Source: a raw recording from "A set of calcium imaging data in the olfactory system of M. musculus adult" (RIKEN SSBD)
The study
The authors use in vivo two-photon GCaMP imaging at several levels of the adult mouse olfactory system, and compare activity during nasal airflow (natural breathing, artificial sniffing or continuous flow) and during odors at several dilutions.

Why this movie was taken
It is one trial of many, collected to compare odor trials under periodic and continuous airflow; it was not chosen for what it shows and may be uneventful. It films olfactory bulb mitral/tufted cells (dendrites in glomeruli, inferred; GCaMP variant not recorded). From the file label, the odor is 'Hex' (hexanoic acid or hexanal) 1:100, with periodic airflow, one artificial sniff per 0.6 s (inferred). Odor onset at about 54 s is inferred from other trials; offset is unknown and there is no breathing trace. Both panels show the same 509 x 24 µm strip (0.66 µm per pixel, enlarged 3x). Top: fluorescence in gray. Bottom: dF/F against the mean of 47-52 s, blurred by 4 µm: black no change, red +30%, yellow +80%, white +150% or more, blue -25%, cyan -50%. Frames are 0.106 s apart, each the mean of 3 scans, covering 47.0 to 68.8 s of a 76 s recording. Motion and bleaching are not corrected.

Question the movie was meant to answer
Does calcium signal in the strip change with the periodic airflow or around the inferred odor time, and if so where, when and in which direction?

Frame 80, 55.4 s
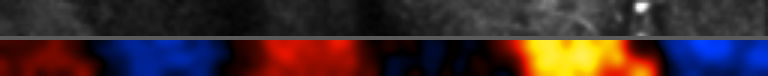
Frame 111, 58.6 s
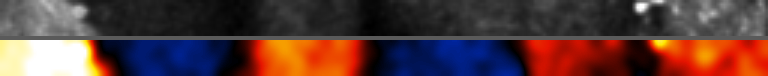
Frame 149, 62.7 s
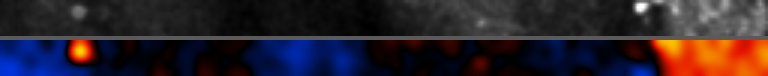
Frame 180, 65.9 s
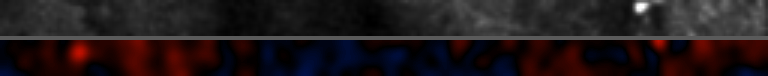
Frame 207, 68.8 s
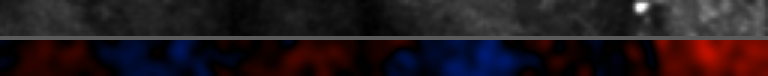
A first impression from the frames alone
A juxtaglomerular-looking cell ignores the first odor pulse, latches on from the second, and outlasts its neighbouring tufts by seconds. Seen: in the kymograph the first pulse gives this place only a modest rise, weaker than the adjacent tufts and not cell-shaped. From about 55.5 s it saturates the scale. Later pulses barely modulate its centre, while the tufts at its edge swing every 0.6 s. After the last pulse it stays clearly raised, then fades until about 68 s while the tufts beside it lie below their mean. Earlier notes report the same in the second periodic trial. Established: some juxtaglomerular neurons, including external tufted cells, can fire long bursts, and somatic calcium clears more slowly than dendritic calcium. Inference: the cell may integrate pulses or be gated by a first-pulse network event. Slow clearance explains the tail, but not obviously the near-absence of a first-pulse response.

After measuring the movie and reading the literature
Smell cell skips first sniff, then stays on
In a mouse's smell centre, one small cell body beside a strongly responding cluster shows no detectable response to the first puff of odor, jumps to several times its resting brightness at the second puff about 0.6 s later, and stays bright for seconds after the cluster's own response has ended, in 3 of 3 trials examined; why is not known.

In one cell, in 3 of 3 trials of one odor, the first reader's observation holds. Its cause does not follow from these movies: no model that had to predict the missing first response did so in all three held-out trials, and spikes, cell type and the effect of pulse number or strength cannot be tested.

A small round body, about 8.6 µm across, lies on the border of the left-hand glomerulus. The glomerulus responds to every odor pulse, its first response being 0.76, 0.79 and 0.84 of its second. The body does not follow. Its raw rise at pulse 1 is 16-22% of that at pulse 2, and soma-free rows at the same distance from the glomerular edge show nearly the same rise. The excess is 0-13 units, against 307-350 at pulse 2. A response of a few percent is not excluded.

From pulse 2 the body climbs in steps over about three pulses, so "latches" is slightly too strong. Most later ripple is spill. After the last pulse the glomerulus falls up to 36% below baseline, while the body decays with a time constant of 2.5-3.3 s and is detectable for 7-8 s. Motion, saturation and repeated frames were excluded, and averaging three scans could not hide a response lasting several frames. One of the repeats used continuous airflow, so periodic airflow is not required.

Of seven bodies or spots measured, this is the only clean case. A spot at (657,2) behaves alike in 3 of 3 trials, but its glomerulus also responds less at pulse 1. A spot at (641,34) does the opposite, which shows that odor had arrived.

A linear filter learned on other trials predicts about twice the observed first-pulse signal. Slow clearance can explain the tail, not the missing start. Threshold plus build-up fits best in sample and predicts both held-out periodic trials, but predicts 222 against an observed 87 in the continuous trial. A model with pulse 1 vetoed by hand holds more evenly, so first-pulse inhibition is a serious rival. I put threshold or build-up at 50% and inhibition at 30%.

The source paper could not be found (a check is the record, without text). The nearest opened paper, PMC4219419, reports that glomerular interneurons have higher thresholds and slow, varied decays. Others report interneuron somata outlasting a stimulus by seconds and facilitation over successive inhalations. What is left is one soma that stays silent at a first pulse its own glomerulus reports well. I did not find that in the passages read. I take it as a clean, repeatable case of a known kind.

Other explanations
1. Inhibition or network gating at pulse 1, released by pulse 2. For: the vetoed-pulse model holds across all three held-out trials (weighted error 54, 47, 43), but the veto is assumed. A second soma-like spot at (657,2) rises only 0.14-0.17 dF/F at pulse 1 and 1.6-1.8 at pulse 2 in 3 of 3 trials, while (641,34) does the reverse in 3 of 3 (2.7/1.1, 2.7/0.9, 1.5/0.7). Against: the right-hand glomerulus beside (657,2) also responds less at pulse 1, so that spot may only follow its input. About 30%.

2. Incomplete odor delivery at the first sniff, with an ordinary high-threshold cell. For: the left glomerulus is weaker at pulse 1. Against: the third glomerulus and the spots at (641,34) and (618,17) are strongest at pulse 1, so odor did arrive. About 12% alone.

3. GCaMP cooperativity on slow, linearly summed calcium. With a fitted exponent of 5.1 it leaves a soma part of 21-48 units at pulse 1. Held out, it overpredicts pulse 1 by 13-28 units and underpredicts pulse 2 by 14-135. It may contribute. About 6%.

4. Neuropil spill, motion, focus or averaging. Spill explains the small raw pulse-1 rise but not a separate peak at pulse 2 or a tail while the glomerulus is below baseline. Shifts are at most 0.3 px. About 1%.

5. Astrocyte or damaged cell. Onset within one or two frames of the glomerulus at pulse 2 argues against it. About 1%.

For the tail, slow clearance against continued firing is not resolved. A small bump at about 62.2 s in main hints at post-odor activity, but slow clearance is enough.

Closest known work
Nearest: PMC4219419 (opened in part). Same: in vivo two-photon imaging; glomerular interneurons have higher activation thresholds than tufted cells, slower and heterogeneous decays, and long stimuli recruit more cells, some with slow rise and decay. Differs: 1 s or 15 s odor, no pulse-by-pulse first-sniff failure in the passages read.

PMC6175855 (opened in part). Same: neuropil follows the stimulus and stops at once, while interneuron somata rise continually and often outlast it by several seconds. Differs: single-glomerulus laser or odor stimulation, no missing first pulse in the passages read.

PMC8059884 (opened in part). Same: facilitating responses over successive inhalations, including to hexanoic acid, with external tufted cell entrainment suggested as a cause. Differs: glomerular glutamate, not a soma departing from its own glomerulus.

PMC6597857 (opened in part). Inhalation-linked dynamics by cell type; excitation outlasting the sensory input. Built around single inhalations.

PMC3578271 (opened in part). Juxtaglomerular neurons sit within 20 µm of their glomerulus, with ON, OFF and inhibited classes. No second-sniff class in the passages read.

PMC6397952 (not opened, abstract only). Mitral/tufted cells coding concentration change across inhalations.

Left as new: one soma that gives no detectable response to a pulse its own glomerulus reports at about 80% strength, then responds fully at the next, resolved pulse by pulse.

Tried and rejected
- Single slow linear filter, free or nonnegative, trained across trials: rejected, overpredicts pulse 1 by about twofold.
- Fixed threshold, and threshold plus facilitation: predict the held-out periodic trials, fail on the held-out continuous one. The second failure was found only when this report was rechecked, and lowered the best explanation from 60% to 50%.
- Pulse 1 vetoed by hand: holds across trials, but is not independent evidence.
- Calcium cooperativity, instantaneous power law, facilitation alone: worse than threshold plus facilitation in sample.
- First Hill fits stopped at an exponent near 1.8 because pulse 1 carried little weight; refitted with it weighted.
- Subtraction of 0.25 x glomerulus was partly circular, since 0.25 came partly from pulse 1; spill from baseline sniffs alone (0.12-0.20) would leave about 40 units in main. The edge-matched control replaced it and leaves 0-13 units.
- Polynomial-background template goes negative at pulse 1 (-53 to -6), an edge bias.
- Pure one-step latch: rejected, the amplitude still climbs after pulse 2.
- The spot at (657,2) as a clean second example: not accepted, its glomerulus also changes after pulse 1.
- Whether the soma follows baseline sniffs: inconclusive. The 1.67 Hz amplitude is near noise in main (0.015 vs 0.012) but above it in Hex_20 (0.041 vs 0.011), where spill is enough to explain it.

